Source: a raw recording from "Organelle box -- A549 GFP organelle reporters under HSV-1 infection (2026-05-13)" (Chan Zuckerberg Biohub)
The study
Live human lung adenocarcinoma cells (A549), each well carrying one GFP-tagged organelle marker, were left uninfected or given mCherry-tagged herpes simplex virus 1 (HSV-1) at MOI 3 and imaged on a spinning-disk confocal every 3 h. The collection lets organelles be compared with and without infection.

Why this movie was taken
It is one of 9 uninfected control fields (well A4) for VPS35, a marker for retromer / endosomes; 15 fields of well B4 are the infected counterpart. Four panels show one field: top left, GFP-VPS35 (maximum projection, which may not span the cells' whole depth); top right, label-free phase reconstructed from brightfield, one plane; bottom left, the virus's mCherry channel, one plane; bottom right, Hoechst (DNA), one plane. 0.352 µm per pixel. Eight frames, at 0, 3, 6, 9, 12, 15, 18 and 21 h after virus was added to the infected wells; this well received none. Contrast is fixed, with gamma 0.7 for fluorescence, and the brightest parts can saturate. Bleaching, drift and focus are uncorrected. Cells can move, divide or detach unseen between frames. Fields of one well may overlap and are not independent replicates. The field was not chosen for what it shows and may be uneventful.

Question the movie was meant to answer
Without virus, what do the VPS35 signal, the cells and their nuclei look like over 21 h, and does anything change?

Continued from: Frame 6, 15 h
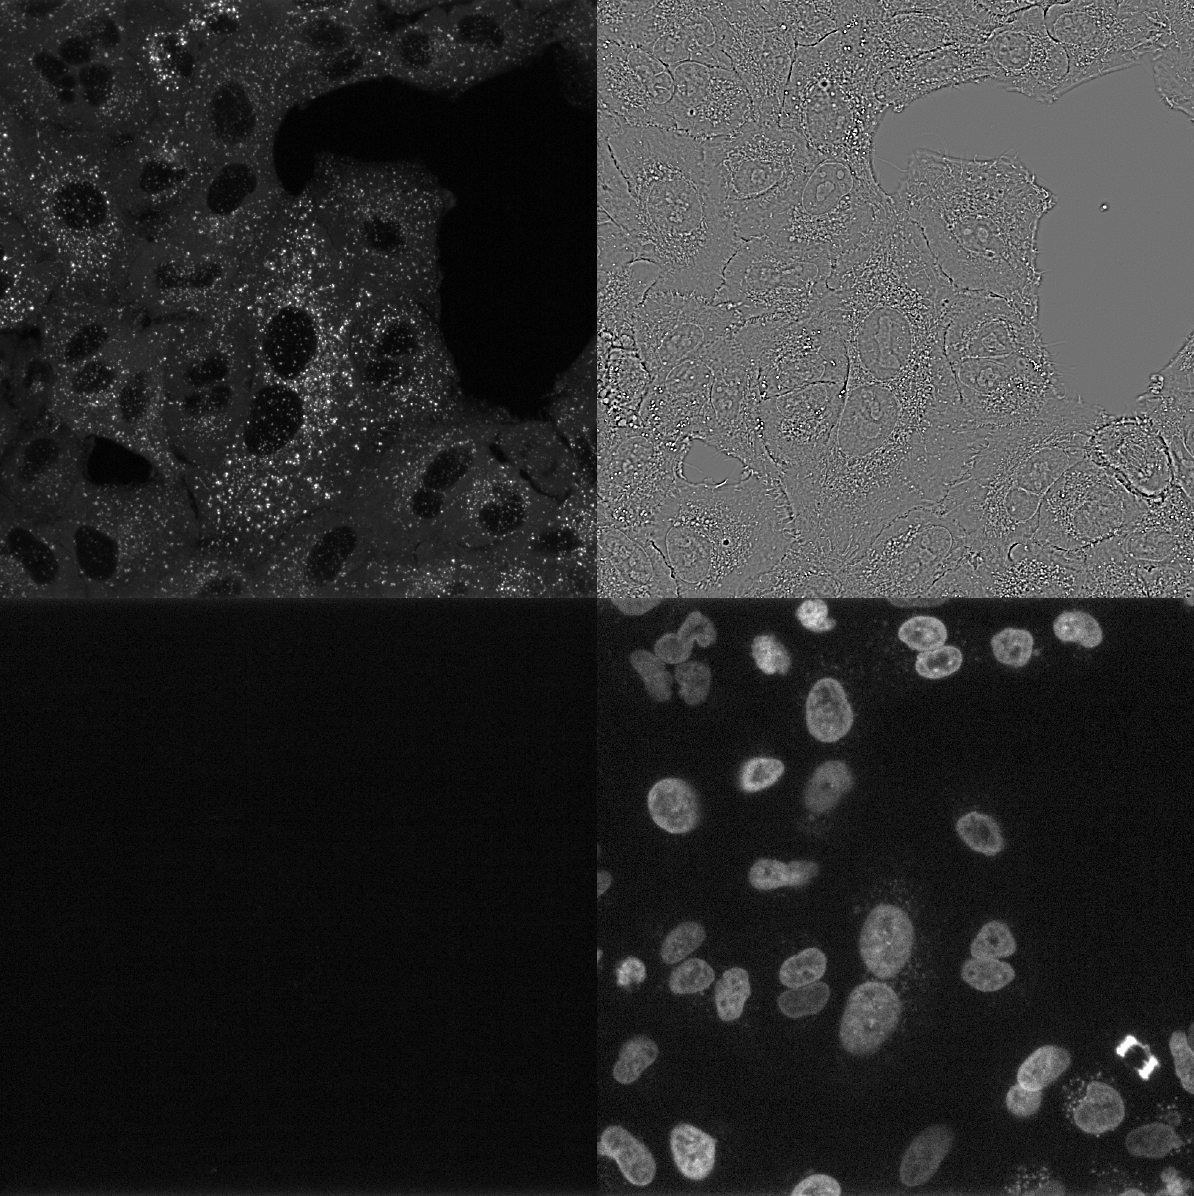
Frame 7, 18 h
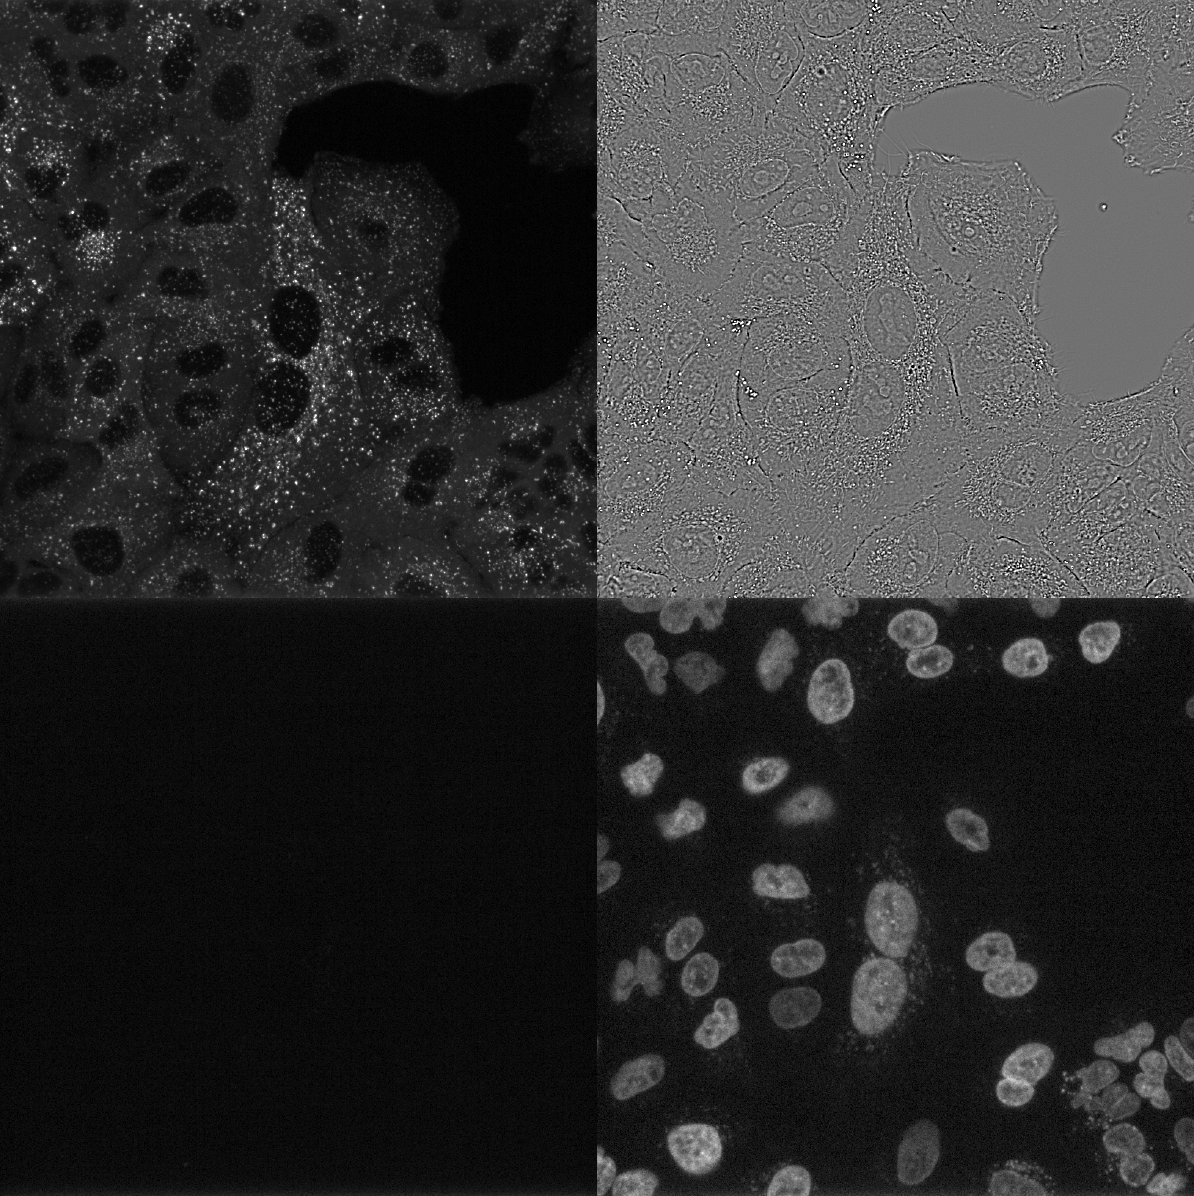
Four uninfected cells have probably completed mitosis since 15 h. In the left sheet, one large round nucleus has become two small, irregular nuclei about 21 µm apart. VPS35 puncta cluster on their outer sides, facing away from each other, consistent with endosomes gathering near the former spindle poles. At the left margin, the rounded cell of 15 h has flattened again and now shows two dim, lobed nuclei side by side.

In the lower sheet, the anaphase cell and its neighbour with Hoechst specks have been replaced by a crowd of small, lobed nuclei, several closely paired. Both cells probably divided, although individual lineages cannot be traced. Lobing could come from lagging or bridged chromosomes, or from normal early nuclear reassembly. VPS35 puncta persist among the nuclei.

The 15 h upper-sheet pair has lost its bright, coarse texture, and its fully visible nucleus has enlarged, supporting recent division. Cells have now closed the small lower gap, and another is spreading into the large one, which has lost about an eighth of its area; the giant cell's puncta-rich cytoplasm now reaches the upper sheet. The first daughter nuclei still touch, and mCherry remains dark.

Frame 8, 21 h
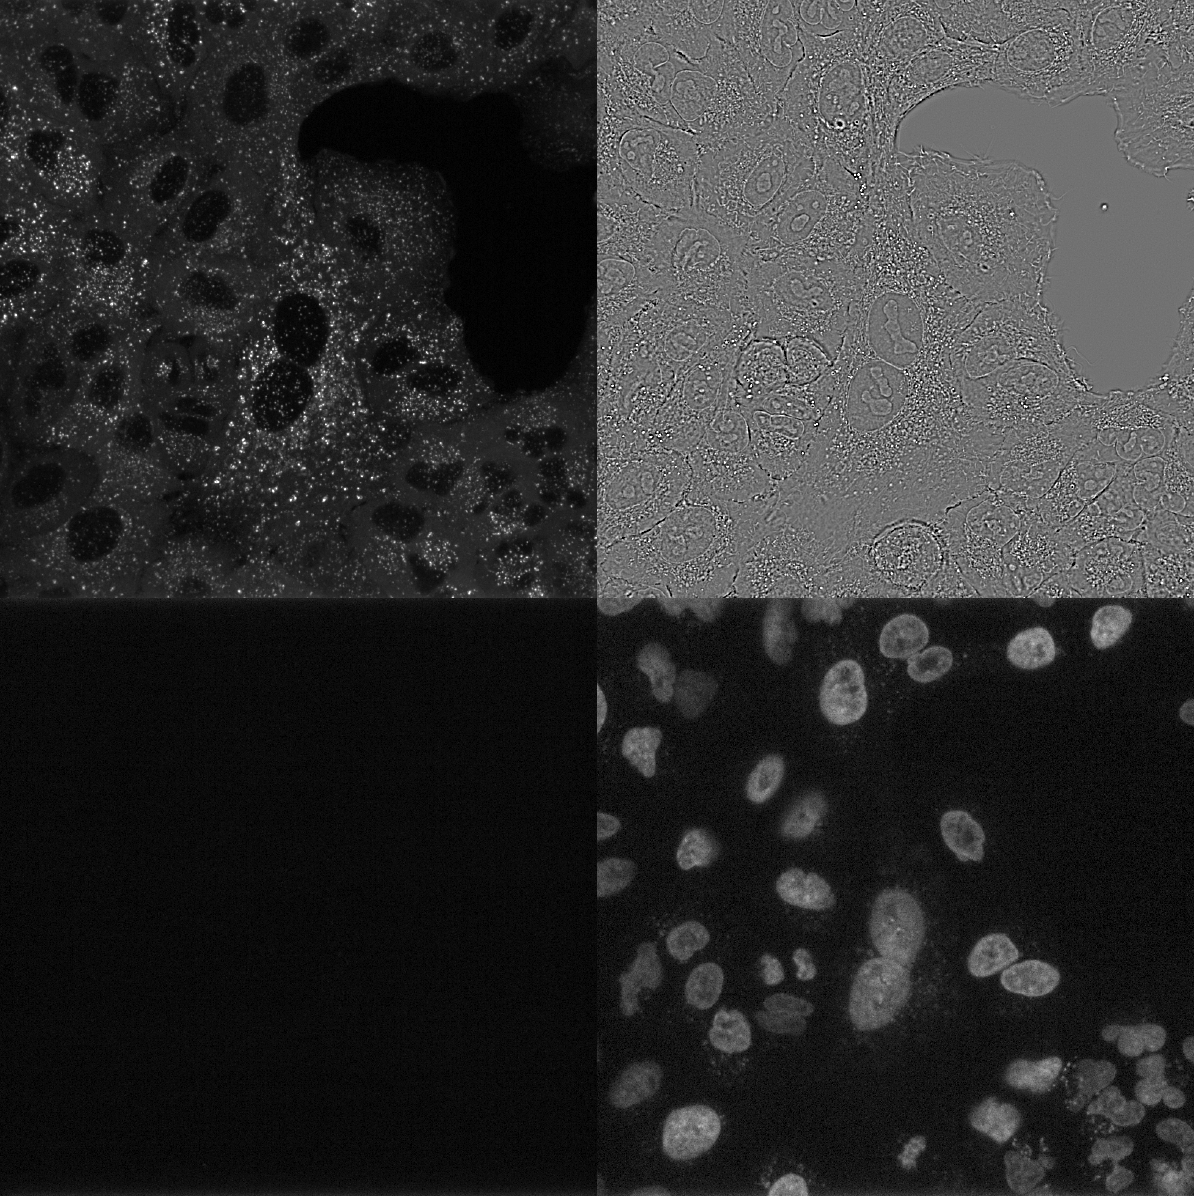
The vesicle-rich cell's two abutting nuclei have each given two: two neighbouring uninfected cells beside the giant cell divided within the same interval. One is in late cytokinesis, its two small, textured nuclei about 11 µm apart in rounded daughters. The other has gone through mitosis too: its two dim, lens-shaped nuclei, about 6 µm apart, lie face to face in VPS35-free areas, with outlines visible in phase, so they have already reformed. Two separate division axes show that these were two cells, not one binucleate cell.

In the lower sheet, a cell with one large and one small nucleus at 18 h has given way to two similar, coarse nuclei about 21 µm apart with a boundary between them in phase. Their total Hoechst signal is nearly unchanged but now evenly shared, so a cell with unequal nuclei probably divided. At the lower edge, another cell has rounded around a compact, irregular chromatin mass, probably in early mitosis, although early apoptosis cannot be excluded.

The left-sheet daughters are now about 40 µm apart, supporting completed cytokinesis. The first daughter nuclei have slid along each other and barely touch, so the binucleate explanation is weaker but unresolved.

The giant cell's VPS35 puncta are still about as concentrated around its nuclei as before. The large gap has narrowed by about a tenth, and mCherry stays dark. Over 21 h, then, division, spreading and nuclear reshaping all occur without virus, while VPS35 remains punctate.

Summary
Uninfected A549 cells keep growing and dividing while sorting cargo through endosomes. Retromer, known to cycle between cytosol and endosome membranes, appears throughout as VPS35 puncta over a dim cytosolic haze, largely excluded from nuclei. About twelve divisions occurred, many inferred from nuclei replaced between frames: late division at 3 h, probable daughters at 6 and 9 h, anaphases at 12 and 15 h, more daughters at 15 and 18 h (one in a cell that rounded at the left margin), and three probable divisions at 21 h, when a further cell was rounding. Mitotic cells rounded; in the two anaphase cells VPS35 puncta were about half as dense as in neighbours or less. Daughters re-spread with puncta, so retromer-bearing endosomes were passed on, and in some they clustered beside the nucleus (15–18 h). Division and spreading raised cell cover from about 66% to 85%: the cleft beside the giant cell closed progressively, the small lower gap had closed by 18 h, and the large gap with its inlets halved, from about 12,000 to 5,900 µm². The giant cell kept its paired nuclei, with puncta crowded around them from the first frame.

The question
Without virus, VPS35 stays punctate, most cells stay spread, and most interphase nuclei remain smooth with visible nucleoli, but the culture is not static: cells divide, close gaps and reshape nuclei. Perinuclear endosome clustering occurs but shows no clear trend in the giant cell. VPS35 fades slowly: haze fell by about 30%, and detectable puncta per area by about 20%. Two other control fields also faded, so this is the uninfected baseline; bleaching, flattening or focus could cause it. Small, lobed nuclei crowd the lower sheet from 18 h. mCherry stays dark throughout, whereas in one infected field it brightens by 9 h while cells contract and puncta thin out much further. The movie answers clearly for appearance, partly for change: 3 h sampling misses most mitoses, and one field cannot represent the well. Rounding, lobed nuclei or clustered endosomes alone therefore cannot indicate infection.

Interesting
1. The giant cell's vesicle-rich neighbour was two cells, probably newborn sisters at 0 h: phase shows a line between lobed nuclei, which smoothed by 12–15 h, and both divided between 18 and 21 h. This would imply a cycle of roughly a day; sisters are known to have similar cycle lengths (PMC7018508). Moderate confidence; test with frequent imaging, a membrane marker and FUCCI.

2. Two cells with paired nuclei behaved differently. The giant cell never divided and may be polyploid and arrested, perhaps senescent; a lower-sheet cell with unequal nuclei probably divided by 21 h into two with similar nuclei. Low to moderate confidence; test DNA content, EdU uptake, p21 and lineage tracking.

3. Extranuclear Hoechst specks, already present near one cell at 0 h, become several times more numerous by 18–21 h here and also rise in two other control fields. The lower sheet's nuclei become strikingly lobed after the 15 h anaphase with joined chromosome masses. Dye may accumulate in lysosomes, and dye plus light may disturb segregation, as the related dye SiR-Hoechst does (PMC10509460). Specks: moderate confidence; damage: low. Test with LAMP1 and Hoechst-free or unilluminated controls, scoring bridges and γH2AX.

